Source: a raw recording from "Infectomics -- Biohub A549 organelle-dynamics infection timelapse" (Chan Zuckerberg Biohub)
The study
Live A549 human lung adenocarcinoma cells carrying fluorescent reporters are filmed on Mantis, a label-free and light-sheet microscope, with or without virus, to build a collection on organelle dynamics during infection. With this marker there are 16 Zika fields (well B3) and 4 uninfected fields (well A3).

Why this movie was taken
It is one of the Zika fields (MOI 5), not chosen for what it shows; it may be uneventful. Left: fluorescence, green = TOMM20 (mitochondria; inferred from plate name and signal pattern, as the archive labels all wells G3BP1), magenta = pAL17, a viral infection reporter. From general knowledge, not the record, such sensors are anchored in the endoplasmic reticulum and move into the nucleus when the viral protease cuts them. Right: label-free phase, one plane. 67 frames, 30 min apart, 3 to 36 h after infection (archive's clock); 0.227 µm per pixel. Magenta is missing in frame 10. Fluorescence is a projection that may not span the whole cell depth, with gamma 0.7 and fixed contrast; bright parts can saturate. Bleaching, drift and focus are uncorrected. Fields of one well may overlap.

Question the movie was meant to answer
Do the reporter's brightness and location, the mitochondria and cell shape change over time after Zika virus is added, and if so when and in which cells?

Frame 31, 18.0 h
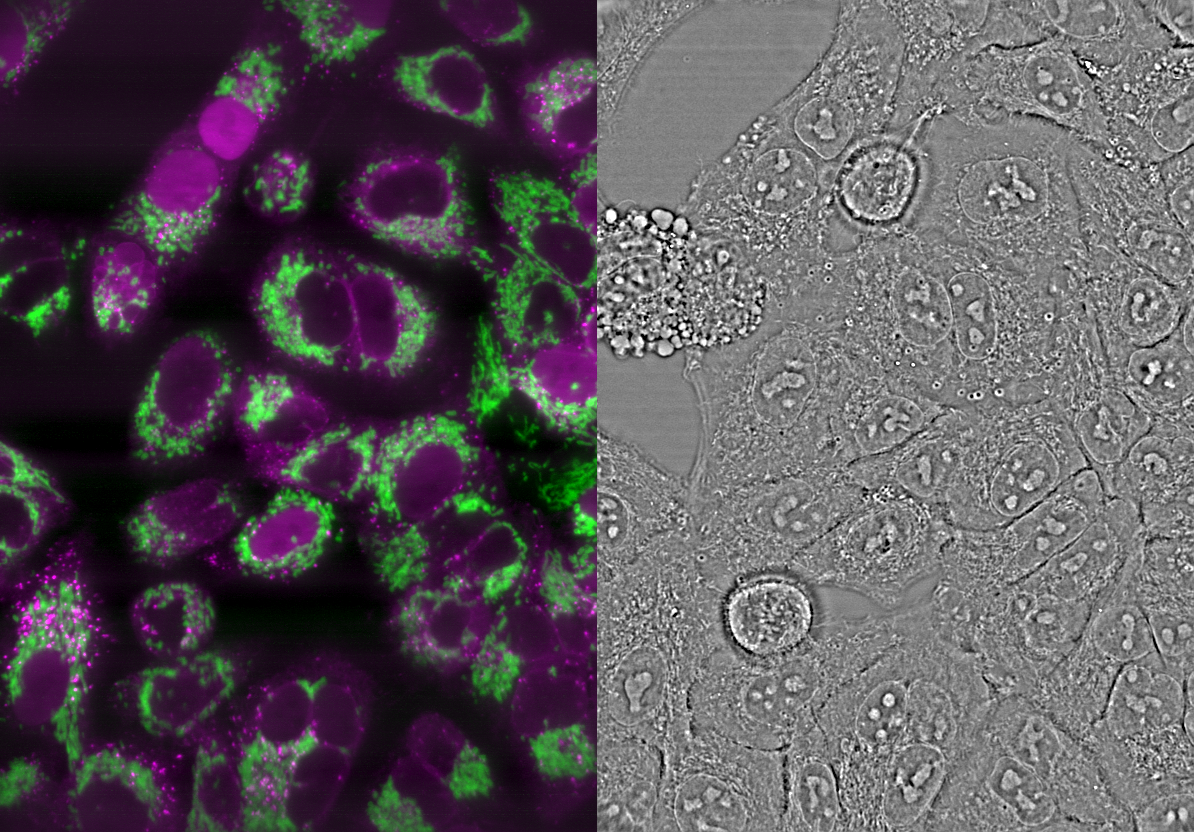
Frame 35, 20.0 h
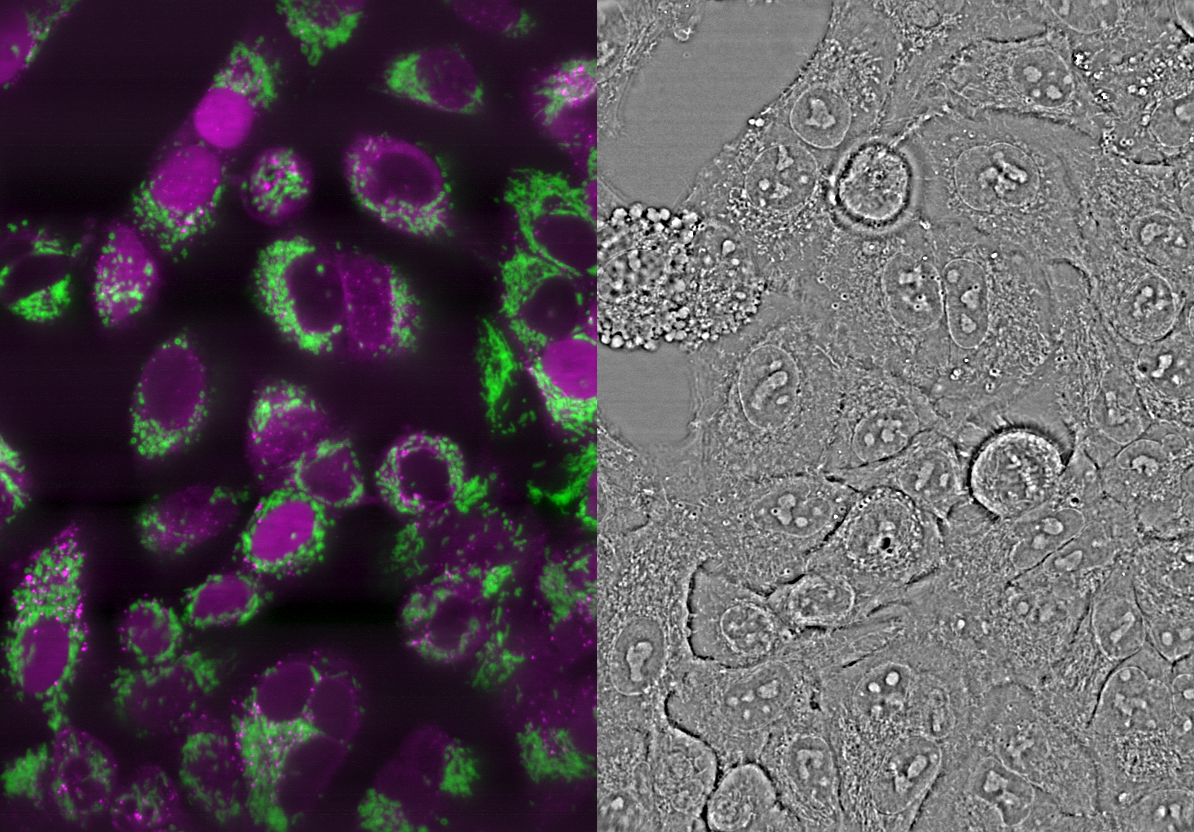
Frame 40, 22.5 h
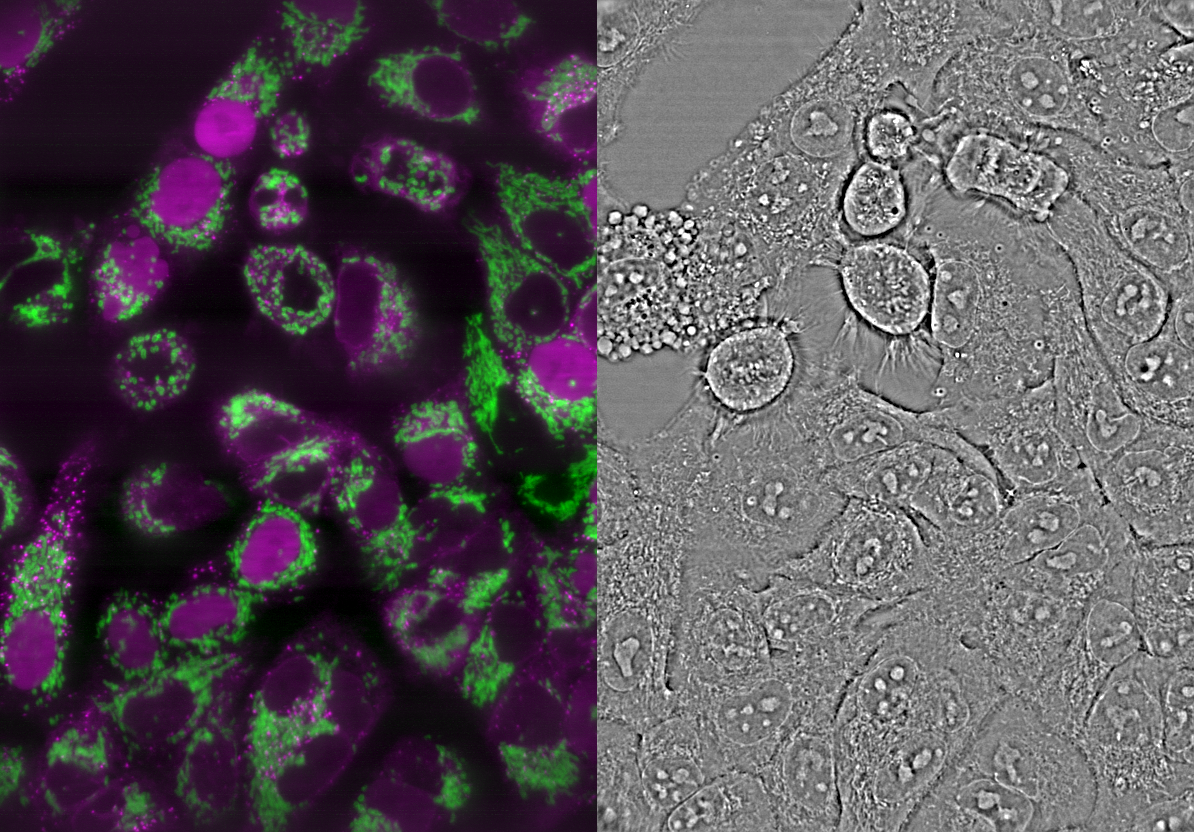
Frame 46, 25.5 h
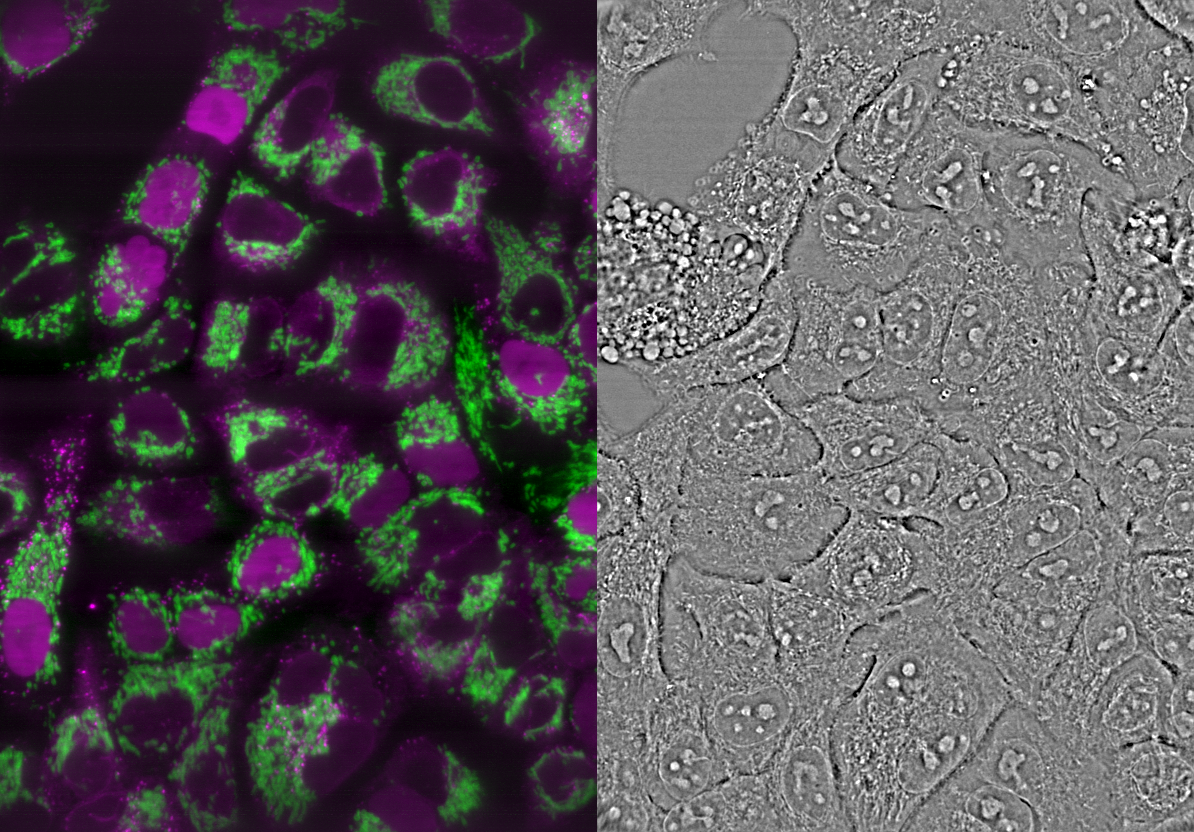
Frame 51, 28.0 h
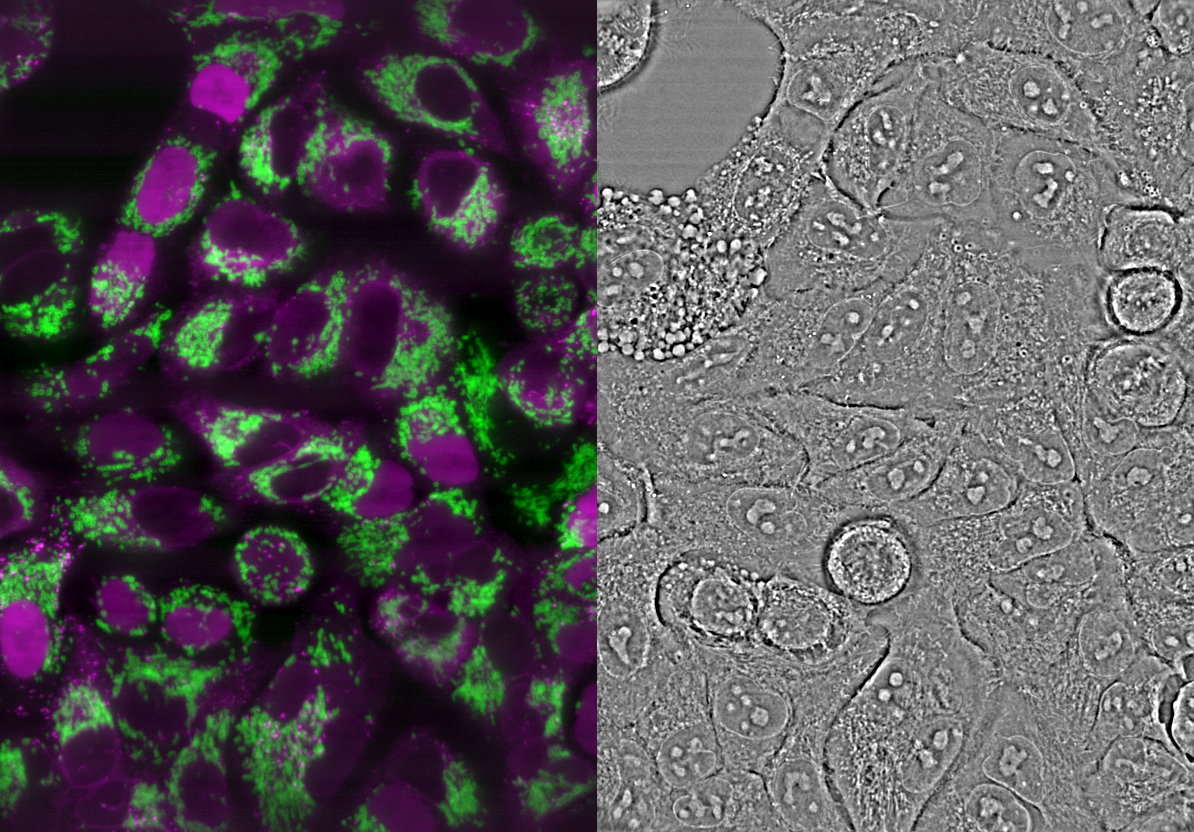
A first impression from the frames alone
Daughters born next to an early reporter-positive cell fill with nuclear reporter, while daughters born farther away mostly stay dim. Seen: both divisions nearest the gap cell (nuclear pAL17 rising since about 13 h) give daughters whose nuclei brighten within hours. One daughter of the 21 h division nearly doubles by 22.5 h. Most daughters of the 22.5 to 23.5 h wave keep only faint nuclei for hours, so re-forming a nucleus is not enough. Inference: either infection is spatially clustered, and mitosis lets reporter already cut at the ER redistribute and be re-imported, or the gap cell passed virus to its neighbours. The 6 to 8 h interval looks short for a complete spread cycle, so shared early infection plus a mitotic boost is at least as likely. Only two divisions support the pattern, and chance clustering is possible.

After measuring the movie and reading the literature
Closeness to an infected cell predicts nothing here
Two pairs of newborn cells near an early infection-positive cell do light up, but newborns that stayed dark for hours were just as often close to a bright cell (4 of 8 against 2 of 4), so closeness does not explain who lights up; what does explain it is not settled.

First, what is missing: infection spread cannot be tested here, because no entry block, protease inhibitor or infection stain exists. The test of my own alternative, that the mother's state decides, came out mixed.

The sighting holds. Daughters of the 18.5 and 21 h divisions brighten within hours, while measured daughters of the 22.5-23.5 h wave stay mostly dim to about 28 h.

The neighbour pattern does not hold. Counting daughters that fill within 5 h, a bright nucleus lay within 25 µm of 2 of 4 fillers and 4 of 8 non-fillers. The first reader omitted a 12 h division whose daughters sit 22-24 µm from the gap cell and are still dim at 36 h. Two supposedly distant daughters are 20 µm from nuclei as bright as the gap cell. In B_3_002003 both daughters of a division near bright nuclei remain dim. Spatial correlation is weak in the main field and absent in two others. Against this, the gap cell was only beginning to fill when the 12 h pair was born, and three of the later daughters fill 7-10 h after birth, one of them unlike its sister.

What does decide is unsettled. One of three mothers of filling pairs was clearly filling before division, in step with the gap cell. The other two had ratios that overlap mothers of dim or slow daughters. Lineage is therefore plausible, not shown. In all three filling pairs at least one daughter soon exceeded the mother, most clearly in B_3_001003, where both daughter nuclei pass the mother's level within about 2 h of anaphase. This suggests re-import of reporter after mitosis, but the pairs were chosen for filling, and other divisions show no such step.

The projection could contribute. It may not span the cell depth, and a rounded daughter with a small thick nucleus can look brighter without more reporter; overlying cytoplasm and mitochondria contaminate some discs; the black point and focus vary between frames. It cannot make filling itself, since filled and empty nuclei share frames and the two uninfected fields show none filled. The contact sheets skip frames, so brief events may be missed.

Nuclear filling by this kind of sensor is published (PMC9640912), and division altering infection progress is known for HSV-1 (PMC5676043). The claim covers twelve daughters in one field plus one traced division in each of three others, all from one well. No wider statement about Zika is made. The first reader's pattern disappears once the omitted division and the other bright cells are counted.

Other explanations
1. Post-mitotic step by re-import (about 40%, not exclusive of lineage). For: in 3 of 3 filling pairs at least one daughter soon exceeds the mother: M1 17 to D1b 27; M2 12.5 to D2b 24 and D2a 17; B_3_001003 mother 10-11 to 15-17 within about 2 h. Against: D1a barely exceeds M1; E1/E2, A-D and the B_3_002003 pair divide without prompt filling; G fills without dividing. Total signal and nuclear volume were not measured.
2. Local clustering of first-round infection (about 20%). Moran's I in main 0.20 (3 neighbours, p=0.035), 0.18 (p=0.054) with sisters thinned, 0.19 (p=0.14) for nearest neighbour; two other fields 0.07 and -0.09 (p=0.20, 0.67). Small hand-picked samples.
3. Virus passed from G (about 5%). Against: 2 of 4 against 4 of 8; M1 rises in step with G; neighbour N, 24 µm away, is dim until about 30 h. Not excluded without an entry block.
4. Projection or focus (about 10% for the step, 3% for filling itself).

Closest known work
PMC9640912 (opened) is nearest: ER-anchored NLS reporter cut by flavivirus protease, including Zika's; in dengue-infected cells nuclear signal starts near 8 h and rises linearly, not in mock. Same: nuclear filling with infection. Differs: the passages read do not treat division or neighbours. Left as new: only the possible post-mitotic step.
PMC5676043 (opened): HSV-1 single-cell imaging; cell cycle, density and motility predict onset, and division strongly affects progress. Differs: DNA virus, other reporter.
PMC6258428 (opened): Zika growth on Vero, sampled every 24 h, so it cannot set a minimum spread time.

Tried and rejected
Tests the claim needs. Run: distance of each daughter to bright nuclei (came out flat), spatial permutation (weak in 1 of 3 fields), uninfected controls (0 of 2 with filled nuclei in the displayed frames), mother's level before division (overlapping, so it came out against a strong lineage claim). Not run: division census of all 16 fields, total nuclear signal by segmentation, field overlap. Cannot be run here: entry block or neutralising antibody, protease inhibitor, infection stain.
Withdrawn: 'sisters generally agree' (A and D do not), and 'the title's cause is the mother'. Discarded: track MA (disc missed the cell); single-frame jumps in E1, E2, P, Q and in the B_3_002003 lower daughter (13 at f52).

